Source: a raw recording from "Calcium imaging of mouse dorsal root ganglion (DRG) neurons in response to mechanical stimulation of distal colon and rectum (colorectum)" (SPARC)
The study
The authors keep ganglia (T12 to S1) connected to the colorectum ex vivo, stimulate the gut mechanically (distension, mucosal shear) and then chemically (acidic hypertonic solution, inflammatory soup), and map which DRG neurons respond and where they lie.

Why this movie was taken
It is one of many recordings, not chosen for what it shows, and may be uneventful. It films the L1 ganglion of a male mouse (14.5 weeks, saline group). VGLUT2 sensory neurons express GCaMP6f (brighter when calcium rises); only a small share of them serve the colon. The stimulus, read from the file name, is fluid flow along the colorectal lining (mucosal shear); its onset is not recorded. Widefield; 172 frames, 0 to 39.9 s, about 0.23 s apart, one in 14 of 2400 kept, so brief events can be missed. Scale not recorded. Top: fluorescence as deposited, reduced in size. Bottom: same field, aligned, each spot's rise over baseline relative to its surroundings (black none, white 4%), lightly smoothed in space and time. It hides field-wide changes; focus shifts, movement or debris can light it up, and rings or crescents are probably dust.

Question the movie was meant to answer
Do any neurons in this ganglion change their calcium signal during the recording with mucosal shear, and if so which, when and for how long?

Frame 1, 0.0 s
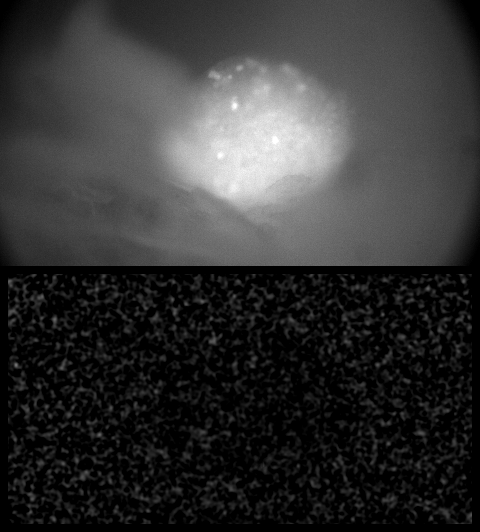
The L1 dorsal root ganglion is a packed cluster of sensory neuron bodies, here glowing as a rounded mass against dim surrounding tissue, probably nerve root and connective tissue. Each neuron sends one branch to the periphery and one to the spinal cord. A small minority of L1 neurons reach the colorectum, through the lumbar splanchnic nerves as known from other work. When flow shears the lining, mechanically gated channels in sensitive endings should depolarise them. Spikes then travel to the ganglion, and where they invade the cell body, voltage-gated channels admit calcium, which brightens GCaMP6f. Known GCaMP6f kinetics predict a rise within tenths of a second and decay over about a second or longer, depending on the spike train.

At the start, no neuron stands out as active. A few cell bodies, several clustered along one edge and others scattered within, are brighter than their neighbours, but a single frame cannot separate raised calcium from strong GCaMP6f expression, dying cells with lost calcium control, or shallow position. The rise-over-baseline map carries only a faint mottle, equally present outside the ganglion, so it is noise rather than signalling. Whether shear has begun is unknown. A responder should appear as a soma-sized spot inside the ganglion that rises and then fades.

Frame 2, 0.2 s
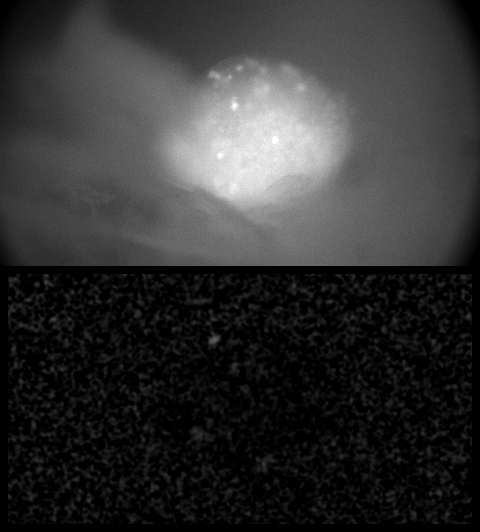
One site in the ganglion is now a candidate for raised calcium, but it is not yet a convincing response. A soma-sized spot stands above the mottle in the rise-over-baseline map, over the cluster of bright cell bodies at the ganglion's edge. It was already faintly there at 0.0 s, so my earlier description of that map as pure noise was too strong.

If the signal is neuronal, one of these cells may be firing a few spikes, spontaneously or because of shear, or it may hold a slightly raised calcium level. The excess is well under the map's 4% ceiling, however, and the cells look unchanged in the raw fluorescence. A slight shift or focus change could produce the same spot among such bright, closely packed cells. Weaker, blurrier patches near the opposite margin, beside the overlying tissue, more probably reflect movement. Persistence followed by a smooth decay would favour calcium.

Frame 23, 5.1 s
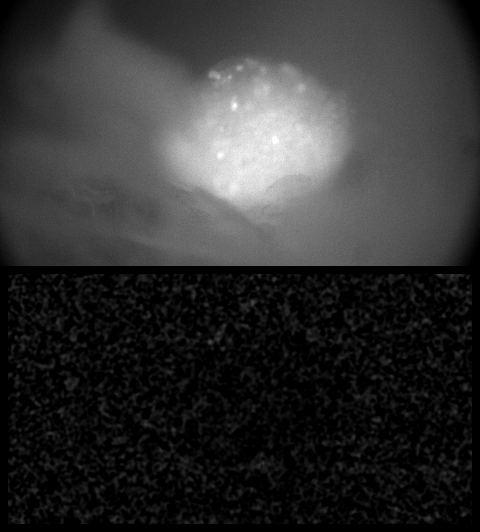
No neuron gives a convincing calcium response over these five seconds, although one may fire a few spikes. Near the ganglion's margin, on the side facing the nerve-like tissue, a faint soma-sized patch emerges after about 1.4 s, peaks near 2 s at well under 1%, and trails off by about 4 s. That course suits a small calcium load being cleared, but it is so close to the mottle that it stays a weak candidate.

The candidate at the ganglion's edge weakens from about 0.9 to 1.9 s, and afterwards only a faint, shape-changing trace flickers over the same cluster of bright cell bodies. The early fading would suit GCaMP6f releasing calcium after a small burst that began before the recording. However, a soma that filled and then cleared its calcium should keep its outline as it dims. The trace changes shape instead, so slight movement or refocusing of these high-contrast cells is the likelier cause.

A spot of similar strength appears briefly at 0.9 s well outside the ganglion, away from its cell bodies, so a signal this weak cannot be taken as firing. The patches near the opposite margin also fluctuate without growing.

The ganglion therefore seems nearly quiet at this sensitivity. Shear may not have started, its few colonic neurons may lie deeper or out of focus, or isolated spikes may raise somatic calcium too little to register.

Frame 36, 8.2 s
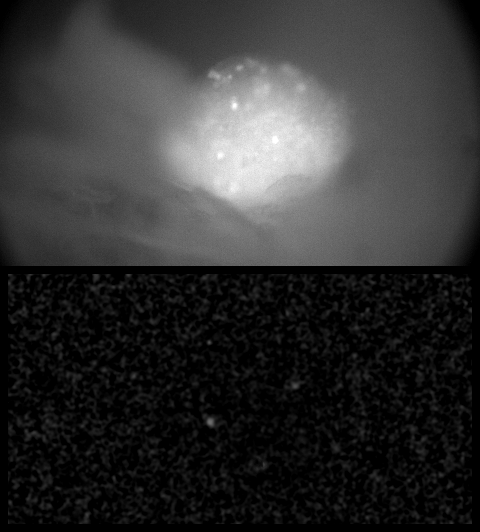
Two neurons now probably raise their calcium one after the other, the first credible responses in this ganglion. The first, near the ganglion's margin on the side facing the nerve-like tissue, is barely detectable at 5.6 s, strongest at about 6.1 to 6.5 s, and lost in the noise by 8.2 s. It keeps a compact, soma-sized outline in one place, and its rise is faster than its fall. That suits a short spike burst followed by calcium clearance and GCaMP6f unbinding.

A second, smaller cell body deeper within the ganglion appears at 7.7 s, as the first fades, and is still brightening at 8.2 s. A tissue shift should disturb both sites, and the brighter cells, together, so their separate timing favours independent firing. The second lies beside a very bright cell, however, so slight movement there is not excluded.

A weaker spot across the ganglion at 8.2 s is only a candidate. Shear could drive these neurons, but spontaneous firing is equally possible without its onset.

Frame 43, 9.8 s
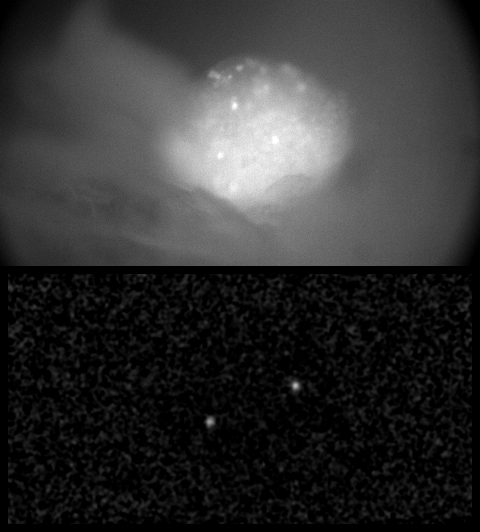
The candidate across the ganglion is now the strongest responder so far: this neuron almost certainly fired a burst. Its soma-sized signal climbs steeply from 8.2 to 8.6 s, peaks near the map's 4% ceiling at about 8.9 to 9.3 s, and is falling by 9.8 s without moving or changing outline. Calcium entering with each spike probably outpaced clearance at first, then clearance and GCaMP6f unbinding took over. Out-of-focus light from neighbouring cells dilutes the percentage, so the cell's own rise is probably larger.

The second neuron fades until it is barely visible at 8.9 s, then brightens again in the same place from 9.3 to 9.8 s, which suits two separate bursts. It dims while the other rises and rises as the other falls, so a shared tissue shift is unlikely, and my worry about movement there weakens.

The first neuron shows no new rise. Repeated, unsynchronised bursts could reflect shear-driven afferents or ongoing spontaneous firing; this interval cannot separate them.

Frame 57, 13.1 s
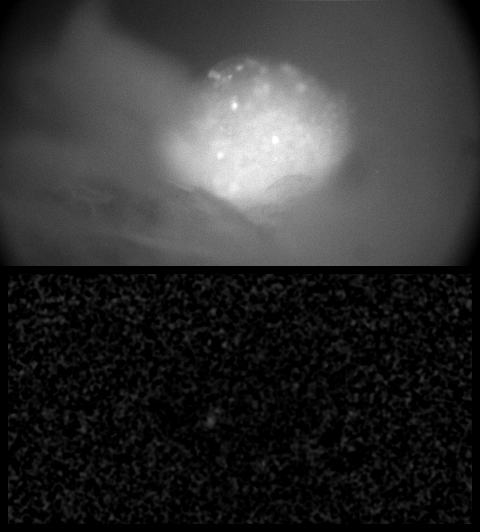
Two neurons keep signalling through most of this interval, then both run down, so the ganglion is nearly quiet by 13.1 s. The strongest responder did not simply decay from 9.8 s: its calcium signal recovers at about 10.0 s, dips near 10.5 s and rises once more at 11.0 to 11.2 s, so it probably fired again, perhaps twice, before clearance finished. It then fades to a trace by 12.6 s and is nearly lost by 13.1 s, a one-to-two-second decline that suits calcium removal and GCaMP6f unbinding after firing stops.

The second neuron peaks near 10.3 s, dips at 11.0 s, rises again to a peak at about 12.4 s, and is weak and less compact by 13.1 s. Its bursts recur roughly every two seconds, which could reflect intrinsic bursting or, as a guess, pulsatile flow at its ending. The strongest responder does not share that rhythm, since its own peaks come about one second apart, so a common drive is unproven. A faint spot near the far margin at 12.6 s is too brief to count.

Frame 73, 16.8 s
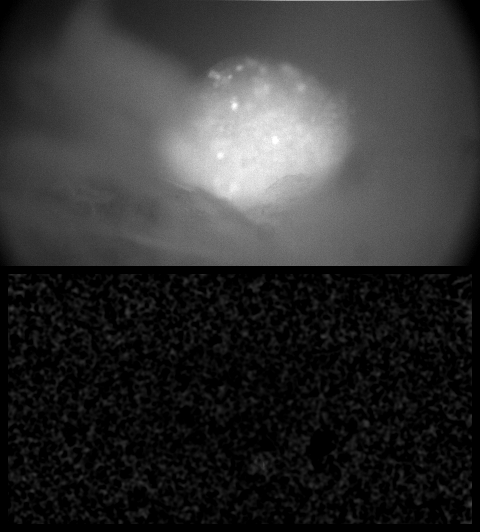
The second neuron probably fires one last, weaker burst, after which the three earlier responders are all near baseline. Its signal is almost gone by 13.8 s, then returns in the same place at 14.2 to 14.7 s, at about 1% and less compact than before, and is lost by about 15.2 s. This comes about two seconds after the previous burst, so the rhythm lasts for one more, weaker cycle and then stops. A run-down like this suits either a cell whose bursting is fading or a rhythmic input that weakens; this movie cannot separate them. A fainter, diffuse hint beside it lingers a little longer, and may be a neighbouring cell or noise.

Near the margin beside the overlying tissue, a patch with no rise at all is a place where the fluorescence falls, by about 2%. It shifts slowly along the margin while the tissue edges stay where they are, so a semi-transparent object is probably drifting over the ganglion and dimming the neurons beneath. The ragged patches next to it, from about 14.2 s, are broader than a filling soma and more probably belong to that shading than to firing.

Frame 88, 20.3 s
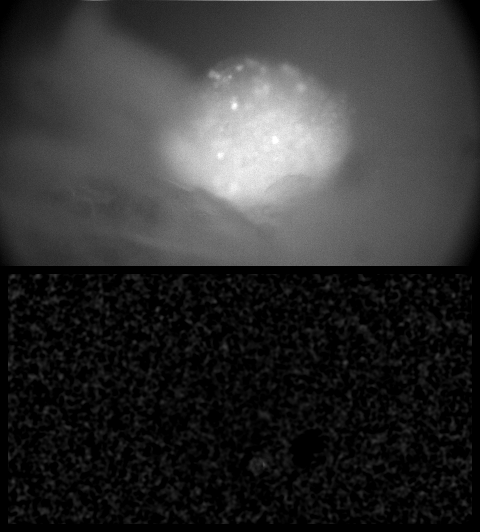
The ganglion stays almost silent, with one possible brief burst. No neuron rises above the mottle from 16.8 to 19.1 s, so the three earlier responders have cleared their calcium and are not visibly firing again. At 19.6 s a small, compact spot appears deep in the ganglion, close to the very bright cell near its middle and several soma widths from any earlier responder, so it would be a different neuron. Only a faint trace is left by 20.3 s. A few spikes would give such a weak, short-lived rise, but a slightly fainter spot appears outside the ganglion at the same moment, so noise remains possible.

Beside the overlying tissue, the area with no rise keeps drifting along the ganglion's margin while the tissue's edges stay still. Calcium in fixed cell bodies would not travel like this, and neither does the tissue, so an object drifting above the ganglion is the likelier cause. Any responder beneath it could be hidden.

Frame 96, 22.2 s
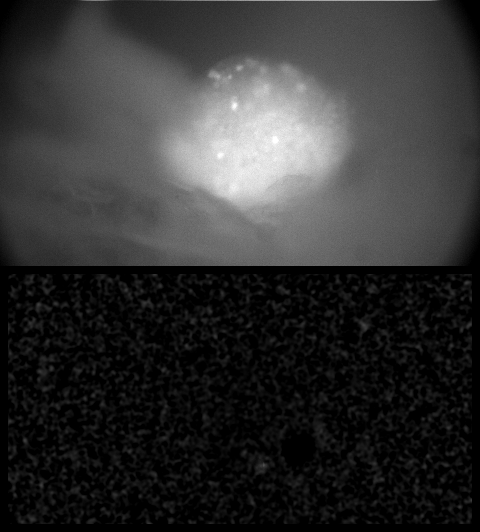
No neuron fires clearly over these two seconds. The possible brief burst at 19.6 s is not followed by another, and the second and strongest responders stay within the mottle. At the first responder's site a bare trace, about 0.3%, hovers from about 21.2 s, too weak to call firing. If shear is still flowing, the endings may have adapted or the flow may be below threshold; if the earlier firing was spontaneous, it has simply lapsed. Single spikes could still go unseen at this sensitivity.

The most persistent new spot lies outside the ganglion, beyond its cell bodies, where it appears at about 21.0 s and is still faintly present at 22.2 s. With no soma visible there, it is probably debris or movement, and it shows that staying in place for a second is not by itself proof of calcium.

Along the margin beside the overlying tissue, the dimmed area keeps drifting slowly, still as an object passing over the neurons would. A ragged patch next to it flickers without filling a soma-shaped outline, so neurons there remain hard to judge.

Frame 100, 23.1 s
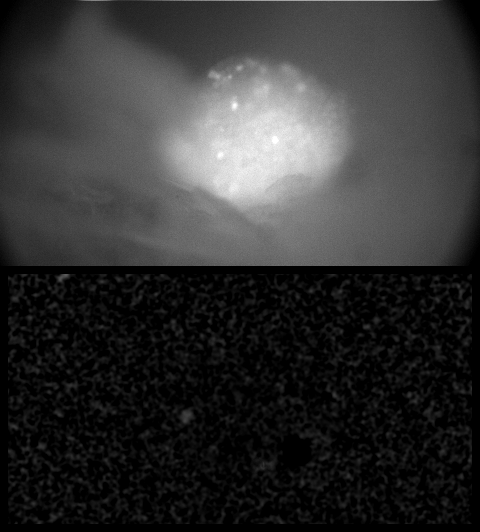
A neuron near the ganglion's margin, on the side facing the nerve-like tissue, is probably firing again and ends the quiet spell. Its soma-sized signal is a bare trace at 22.6 s, clear at 22.9 s and slightly stronger at 23.1 s, staying compact and in one place. A climb over about half a second suits calcium entering with a short run of spikes, faster than the cell can clear it. The site lies close to where the first responder signalled near 6 s and is probably the same cell, which would make it an intermittent firer with a gap of some 17 s.

The rise is still modest, well below the strongest responder's peak, so a smooth decay is needed to confirm it. The other two responders stay silent, which argues against a shared surge of drive, but shear and spontaneous firing remain indistinguishable. The spot outside the ganglion fades away by 23.1 s.

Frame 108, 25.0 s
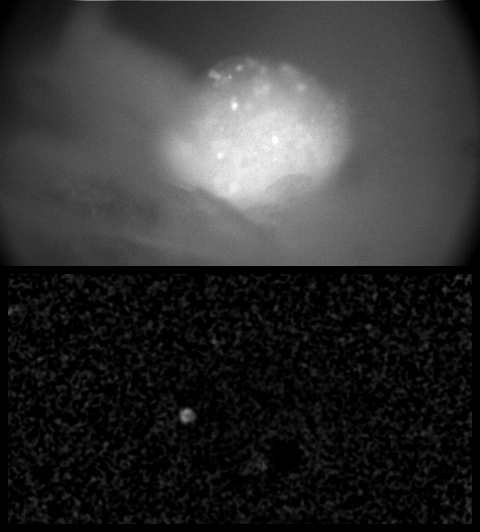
The neuron near the margin facing the nerve-like tissue is filling with calcium in stages, so it is probably still firing and not just spending one short burst. Its soma-sized signal holds a modest, slightly wavering level from 23.1 to 24.3 s, then climbs clearly through 24.7 s to its strongest yet at 25.0 s, still below the map's ceiling. Ongoing low-rate spikes would keep entry roughly balanced with clearance, and a faster run would then push calcium up. The short run of spikes I proposed at 23.1 s was therefore too brief a reading.

The soma now has a slightly dimmer centre, which would suit a nucleus that largely excludes GCaMP6f, as known from other work. Dust can also make rings, but this stepwise brightening in one place favours a cell.

A tiny spot at the ganglion's far edge, around 23.8 to 24.0 s, is too small and faint to count. No other soma joins in, so the drive appears confined to this neuron, whether from shear or spontaneous.

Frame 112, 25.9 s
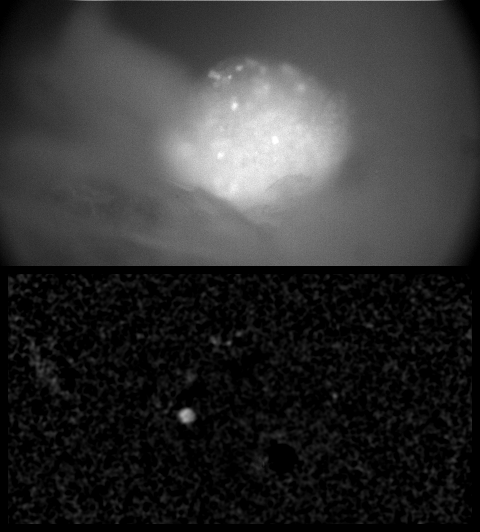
The neuron near the margin facing the nerve-like tissue keeps accumulating calcium, so it is probably still firing about three seconds after its signal emerged. Its soma-sized signal strengthens gradually from 25.0 to 25.9 s without shifting or spreading, and shows no decay yet. This slower climb suits calcium entry still slightly outpacing clearance during sustained spiking, a longer discharge than any single burst seen earlier. The dimmer centre has largely filled in, so my nuclear reading at 25.0 s was too confident; noise could have produced it.

From about 25.4 s, faint ragged patches appear together in the nerve-like tissue, at the ganglion's margins and over the cluster of bright cells. Such shared changes at high-contrast edges, including where there are no somata, suit slight movement or refocusing better than recruitment of new neurons. That shift could inflate the last part of the neuron's rise, but not its earlier onset. One clearly active neuron still does not show that shear is driving it.

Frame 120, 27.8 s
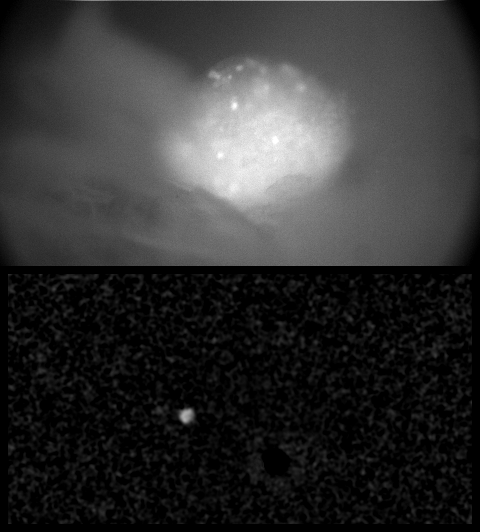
The neuron near the margin facing the nerve-like tissue has stopped gaining calcium and now holds a plateau, so entry and clearance are probably balanced during steady firing. Its soma-sized signal stays at about the same strength from 25.9 to 27.8 s, with only small flickers, some five seconds after it emerged. The strongest responder faded within one to two seconds once its signal began to fall, so a plateau this long needs continuing calcium entry or unusually slow clearance in this cell. Sustained spiking is the simpler reading and would suit a slowly adapting ending under steady shear, but tonic spontaneous discharge would look the same.

The ragged patches in the nerve-like tissue and over the cluster of bright cells fade by about 27.1 s while the neuron's signal persists. That weakens my concern that the shared shift had inflated its rise. No other soma joins in, although neurons beside the overlying tissue remain hard to judge.

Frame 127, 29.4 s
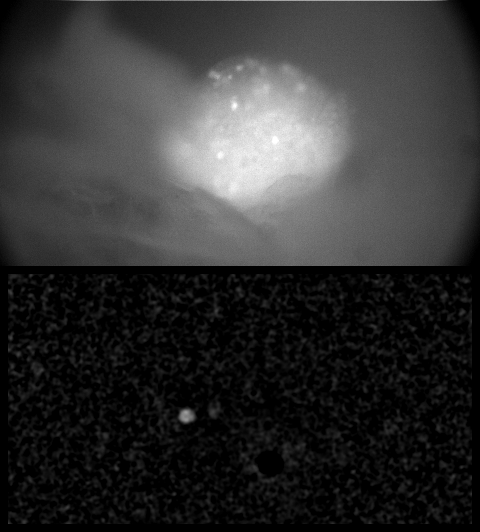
The neuron near the margin facing the nerve-like tissue is probably beginning to fire more slowly, because its calcium has started to sink from the plateau. Its soma-sized signal stays in place but steps down by roughly a tenth at about 28.2 s and holds that level to 29.4 s, more than six seconds after it emerged. A loss this small, well short of the decay expected once spiking stops, suits continuing discharge with slight adaptation or a small fall in drive.

Another soma deeper in the ganglion may be joining in. A faint patch emerges at about 28.5 s, is clearer by 28.9 to 29.2 s and remains weak at 29.4 s. A few spikes could produce this rise of about 1%. It lies just beyond the second neuron's site, more than one soma width away, so it is probably a neighbour. Its outline is ragged and uneven, which keeps it tentative, although the very bright cell nearby does not visibly move. If it is calcium, the later onset argues for independent firing or a different threshold, and does not identify shear as the cause.

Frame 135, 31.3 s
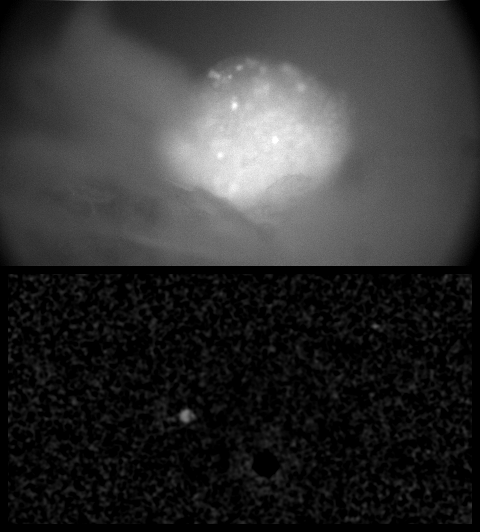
The neuron near the margin facing the nerve-like tissue probably keeps slowing its firing, because its calcium goes on sinking without collapsing. Its signal dims modestly from 29.6 to 31.3 s and its compact outline shrinks a little, but it stays in place and well above the mottle, at about three quarters of its plateau. Had spiking stopped at 29.6 s, a fall like the strongest responder's would have nearly erased it by now, so some calcium entry probably continues. A slowly adapting ending under steady shear could slow this way, as could waning spontaneous discharge. Calcium-activated potassium channels, known in sensory neurons, might contribute, but this movie cannot test that.

The possible neighbouring soma fades to a trace by about 30.1 s and is lost by 30.6 s. That suits a few spikes followed by clearance, but its ragged outline keeps it tentative, and it did not become sustained. A tiny spot outside the ganglion from about 30.6 s has no visible soma and does not count.

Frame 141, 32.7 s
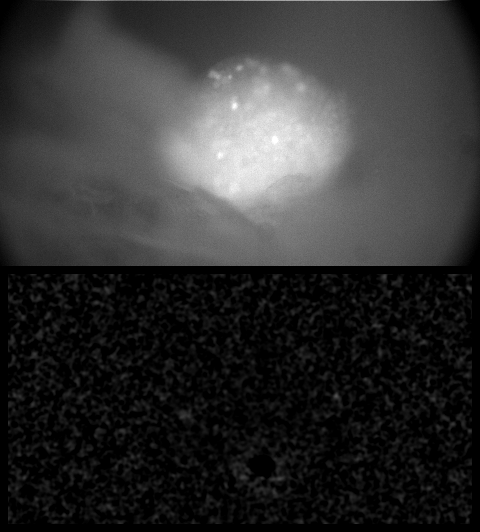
The neuron near the margin facing the nerve-like tissue has probably stopped firing, or nearly so, ending a discharge of roughly nine to ten seconds. Its signal dims only slightly until about 31.7 s, then falls steadily to a bare trace at 32.7 s, while the soma stays in place. With little new calcium entering, pumps and buffers would clear what remains and GCaMP6f would unbind.

This is the smooth decay I wanted at 23.1 s, and it makes a true calcium response much more convincing than movement. It also weakens slow clearance as the cause of the plateau: this cell loses its signal in about a second, so continuing spikes probably sustained it.

The gentle decline followed by a quicker fall suits firing that slows and then stops, through adaptation, the end of shear, or a lapse in spontaneous activity. No other soma convincingly takes over; a tiny spot near the far margin at 32.7 s is too faint to count.

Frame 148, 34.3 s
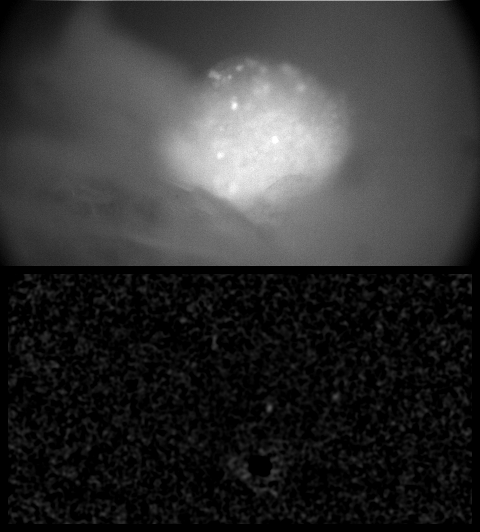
The neuron near the margin facing the nerve-like tissue has cleared its calcium, while a cell body deeper in the ganglion is probably starting to fire. The first cell's faint trace at 32.7 s sinks into the mottle by about 33.1 s and does not return, so its long discharge has probably ended.

The deeper signal is first detectable near 33.6 s, then strengthens in one place to 34.3 s. It sits against the very bright cell near the ganglion's middle, well away from the second neuron, so it is a neuron not yet seen to respond. A climb over about 0.7 s suits a few spikes. It is small, about 1%, and still well below the map's ceiling, but the bright cell beside it holds still, which favours calcium over movement.

The tiny spot near the far margin fades by 33.1 s but reappears in the same place from 33.8 s. This is also where a brief trace appeared near 24 s, so it may be a neuron that fires a few spikes from time to time. An elongated trace over the edge cluster from 34.1 s suits slight movement better. Independent firing still cannot be tied to shear.

The drifting area with no rise is now round and darker, cutting the light by about 8%, and has almost stopped near the margin. It is probably debris coming to rest and into focus, and it still hides any neuron beneath it.

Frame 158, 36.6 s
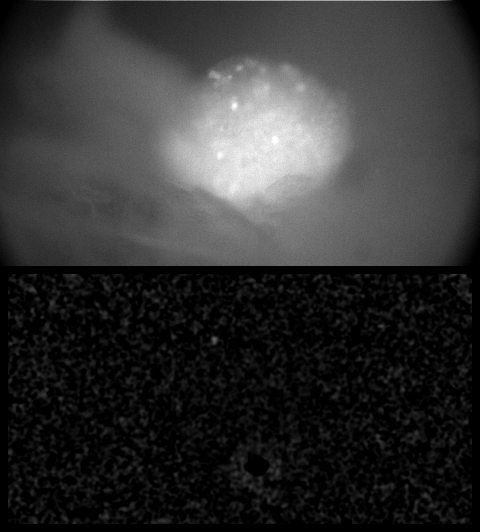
The deeper neuron has probably ended a short run of spikes, because its calcium signal weakens from 34.3 s and is lost in the mottle by about 35.5 s without changing place. That decline of about a second suits clearance and GCaMP6f unbinding, and resembles the earlier decays. The candidate near the far margin lasts slightly longer, still clear at 34.8 s, a trace at 35.0 s and then gone. The two spots overlapped closely in time, so a common drive or a small shared movement is possible, and both stay tentative.

A cell in the bright cluster at the ganglion's edge is now a weak candidate. From about 35.9 s a faint trace there strengthens into a compact spot by 36.6 s, which could be calcium entering with a few spikes. Slight movement has produced similar traces over these high-contrast cells, so only a soma-shaped decay would make firing convincing. The long-firing neuron stays silent.

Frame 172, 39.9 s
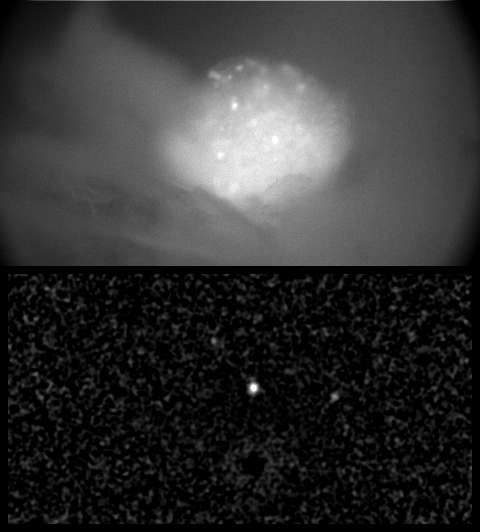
A neuron deep in the ganglion almost certainly begins a strong burst just before the recording ends. Its compact, soma-sized signal is absent at 38.7 s, emerges at 39.0 s, is clear by 39.4 s and near the map's ceiling at 39.9 s, where the cell body is just discernible in the raw fluorescence. So steep a rise in one place, to about 4% in one second, suits calcium pouring in with rapid spikes, though its decay is not recorded. It lies several soma widths from the second neuron and from the weak deep spot of 34 s, so it is a newly active cell.

A weaker spot near the far margin rises at 39.7 to 39.9 s, in the same place as the traces near 24 and 34.5 s. Both sites also showed faint traces at 37.8 s, so a shared drive is possible. The repeated position makes a neuron more likely there, but the mottle is stronger in this last frame, so it stays tentative.

The edge-cluster candidate fades, turns ragged, then sharpens again from 38.7 s without a clean decay, so movement remains as likely as firing.

The ganglion therefore contains a few intermittently active neurons, but without shear onset, their link to shear remains unproven.

